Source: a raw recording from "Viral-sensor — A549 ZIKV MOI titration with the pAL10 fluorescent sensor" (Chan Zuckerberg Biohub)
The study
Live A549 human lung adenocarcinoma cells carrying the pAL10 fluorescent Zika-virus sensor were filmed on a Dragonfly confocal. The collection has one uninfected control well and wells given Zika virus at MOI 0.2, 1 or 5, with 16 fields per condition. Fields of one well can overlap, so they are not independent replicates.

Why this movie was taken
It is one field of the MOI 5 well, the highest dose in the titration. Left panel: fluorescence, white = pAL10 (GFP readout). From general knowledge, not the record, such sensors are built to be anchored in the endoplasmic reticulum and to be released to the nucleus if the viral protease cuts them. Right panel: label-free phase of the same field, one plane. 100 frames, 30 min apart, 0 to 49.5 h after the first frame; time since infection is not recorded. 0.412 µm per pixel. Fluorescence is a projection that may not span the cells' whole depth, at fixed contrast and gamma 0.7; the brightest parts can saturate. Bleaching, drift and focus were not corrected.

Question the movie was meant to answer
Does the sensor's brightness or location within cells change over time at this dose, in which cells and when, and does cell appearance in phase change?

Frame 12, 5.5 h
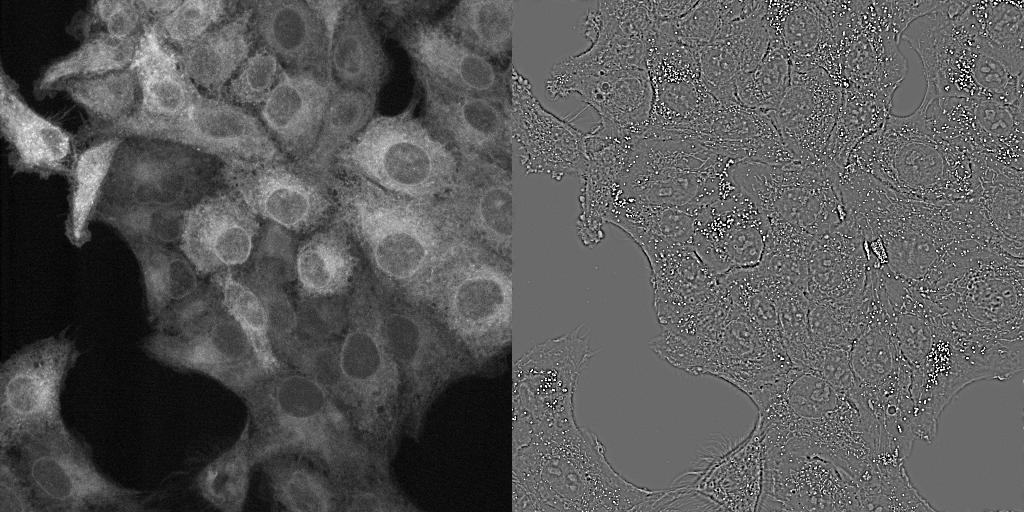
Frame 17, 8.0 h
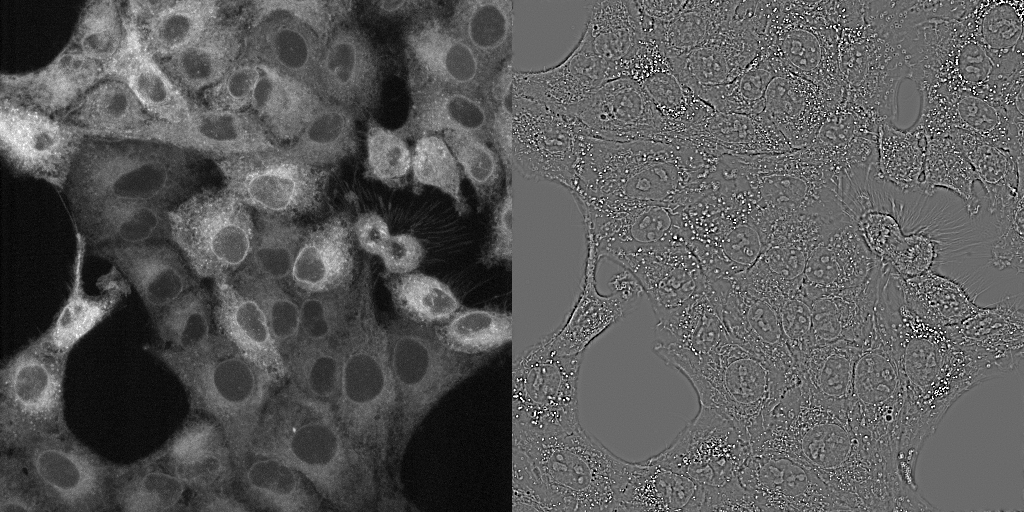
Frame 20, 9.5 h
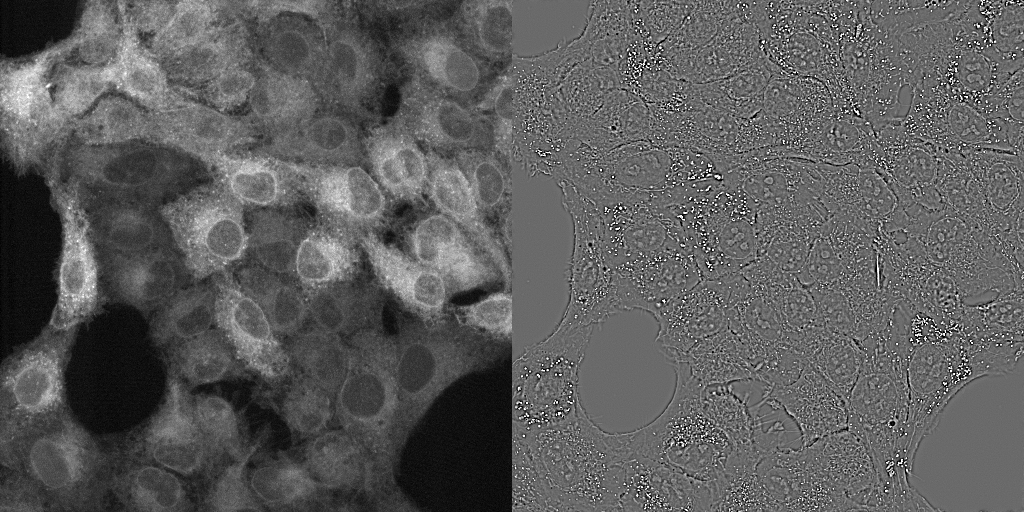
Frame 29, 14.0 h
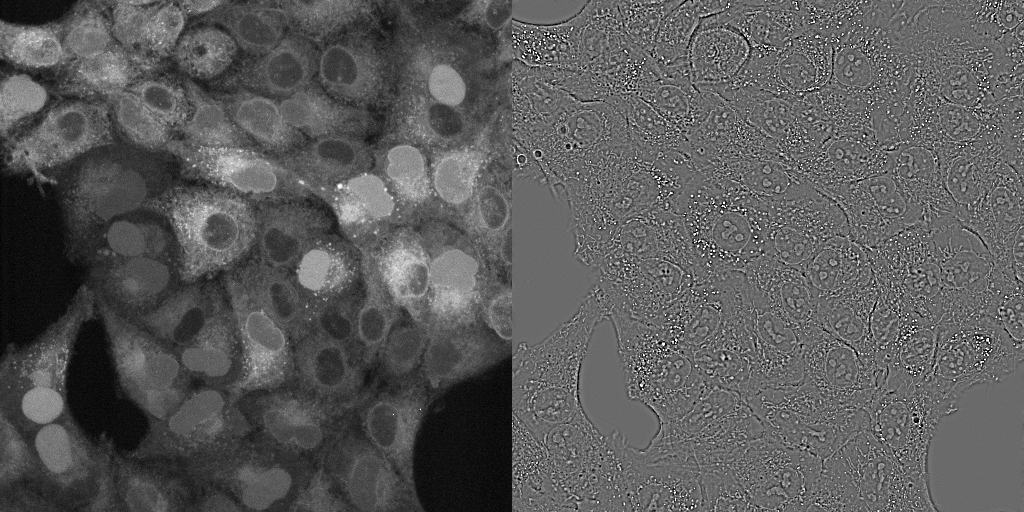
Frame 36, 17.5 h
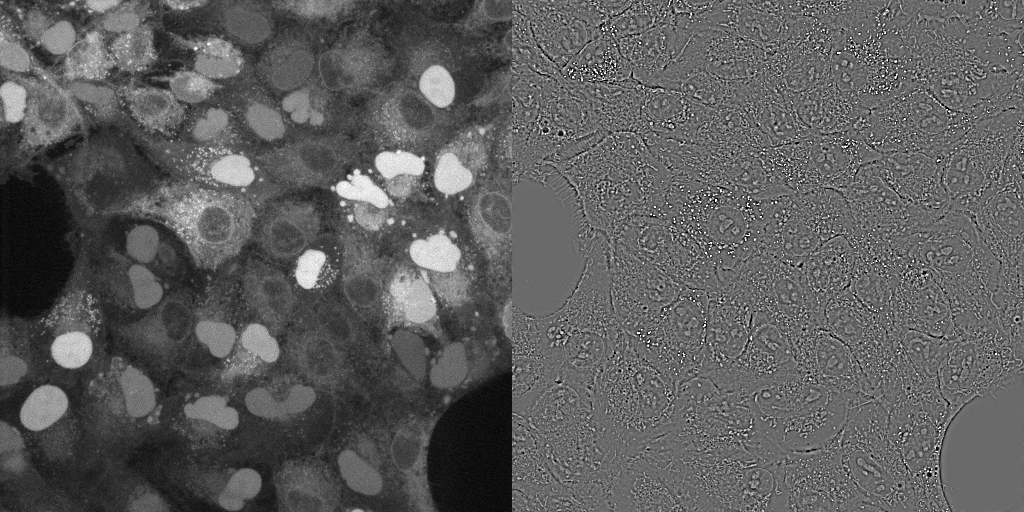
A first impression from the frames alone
Cytoplasmic sensor puncta appear before nuclei fill. Up to about 7 h the bright cells hold the sensor as a fine ER mesh with few discrete dots. By 9.5–11 h several show many small bright puncta while their nuclei are still rimmed and dim. Nuclear filling follows in most of them at 12–15.5 h. The puncta could be early ER remodelling by viral proteins, ER-phagy or sensor clustering, and might mark infection before protease release is detectable. The granular cell is an important exception to a fixed delay: it is punctate early but fills only at 26–28 h, so puncta may mark a stage that can stall before cleavage.

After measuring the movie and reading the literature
Sensor dots appear in uninfected cells too
Bright cells do gain small sensor dots a few hours before some of their nuclei light up, but cells in both uninfected movies gain them too, one at a similar pace and one a few hours later, so the dots cannot by themselves be read as an early sign of Zika infection.

Tests the claim needs, first: dots should be rare in uninfected cells, and should predict filling. The first came out against the claim in 2 of 2 uninfected fields; the second showed no prediction but is underpowered in bright cells. An ER, lysosome or viral-protein marker and replicate wells are missing.

What the first reader saw is there. Bright A549 cells in this MOI 5 field hold the sensor as a mesh in the first hours, and by frames 19-24 (9-11.5 h) several carry many small dots while their nuclei are still rimmed and dim. Unmistakable dots rise from 0.14 to 0.52 per 1000 px between frames 1-6 and 25-30, while holes in the mesh do not become more visible, so sharper focus is unlikely to be the whole cause. Three of five tracked bright cells show the rise clearly; one stays almost free of dots. The granular cell fills only around frames 55-58 (27-28.5 h).

The infection reading is not supported. By the same hours dots rise about 3- and 4-fold in the two uninfected fields (0.09 to 0.28, 0.11 to 0.45) and from 0.04 to 0.42 at MOI 0.2, where one nucleus was seen to fill. One uninfected field later reaches 1.72, plain to the eye, with no nucleus seen to fill. In main, dots at frames 23-25 did not separate 17 cells that filled by frame 32 from 10 that did not (AUC 0.39, p = 0.35); density followed sensor brightness (Spearman 0.80). Excluding cells already filling leaves AUC 0.44, p = 0.67.

Against this reading: one uninfected field lags, with 0.06 at frames 19-24 against 0.42 in main and 0.56 in another MOI 5 field, and part of its later rise may be sharper mesh. Only two bright cells were unfilled, so brightness-matched prediction is barely tested. A few hours' acceleration by infection remains possible, at about 12%.

Seen: dots, with and without virus. Inferred: that strong sensor expression in culture causes them, by clustering or lysosomal turnover. Projection may not span the cell, and the nuclear ratio jitters between frames, so single-cell counts are noisy; this could distort onset times but not easily create dots lasting hours.

No paper accompanies the record. The nearest opened, PMC5850402, follows an ER-released Zika reporter in A549 and reports nuclear filling from 8-9.5 h; the passages read do not describe dots. 'Artefact' here means reporter behaviour unrelated to infection, not imaging error. Practical lesson: dots of this sensor need brightness-matched uninfected controls before being used as an infection marker.

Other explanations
1. Virus-driven ER remodelling or ER-phagy before detectable cleavage: for, onset at 9-11.5 h just before filling in 3 tracked cells, and one uninfected field lags; against, the other uninfected field and the MOI 0.2 field keep pace and there is no link to filling. About 5% as main cause, about 12% as a real accelerating effect.
2. Focus, projection or mesh nodes read as dots: for, jitter and some nodes circled in the overlay; against, strict dots triple while hole density is flat in main and dots persist for hours. About 8% as main cause.
3. Dots unmasked as protease drains the mesh: plausible for the stark dots around filled nuclei at frames 30-38 but cannot explain unfilled or uninfected cells.
4. 'Stalled stage' in the granular cell: 1 of 1 cell, as expected of a bright cell that filled late. Late or secondary infection is simpler; untestable here.

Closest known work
Nearest: PMC5850402 (passages read), ZIKV-NLS-GFP ER reporter in A549; nuclear GFP first seen at 8-9.5 hpi, none in mock. Same reporter principle and cell line; no pre-filling dots in the passages read. Left as new: only that the pAL10 sensor forms dots with or without virus, a caution about the reporter.
PMC9640912 (passages read): FlavER in DENV-infected U2OS; translocation from about 8 h, perinuclear ER signal rises with it and not in uninfected cells. ER intensity, not dots.
PMC12336820 (passages read): cleavage depends on ER subdomain; a tubule reporter is not cleaved by DENV protease. Might explain dots that survive filling; untested here.
PMC13288479 (passages read): aggresome-like clusters of ZIKV/WNV replication vesicles in A549, fixed stain; a different structure.
PMC12393879 (search summary only, not opened): a tagged inner-nuclear-membrane protein can reach lysosomes; analogy only.

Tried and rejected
Counts normalised only to local contrast: noise-prone once cytoplasm dims, replaced by brightness-matched pixels with an absolute threshold. Windowed medians were mostly zero; at frames 19-24 they favoured MOI 5 (0.7 and 0.8 in two fields, 0.0 in the third) over uninfected (0.0, 0.0), but MOI 0.2 had 0.7. Hole density as a focus control is flat in main but rises in field_0_3_001003 (0.21 to 0.49), so part of that field's rise may be sharper mesh. Checks gave no output and were rerun. The bright-only fate test (7 against 2 cells) is too small to use.

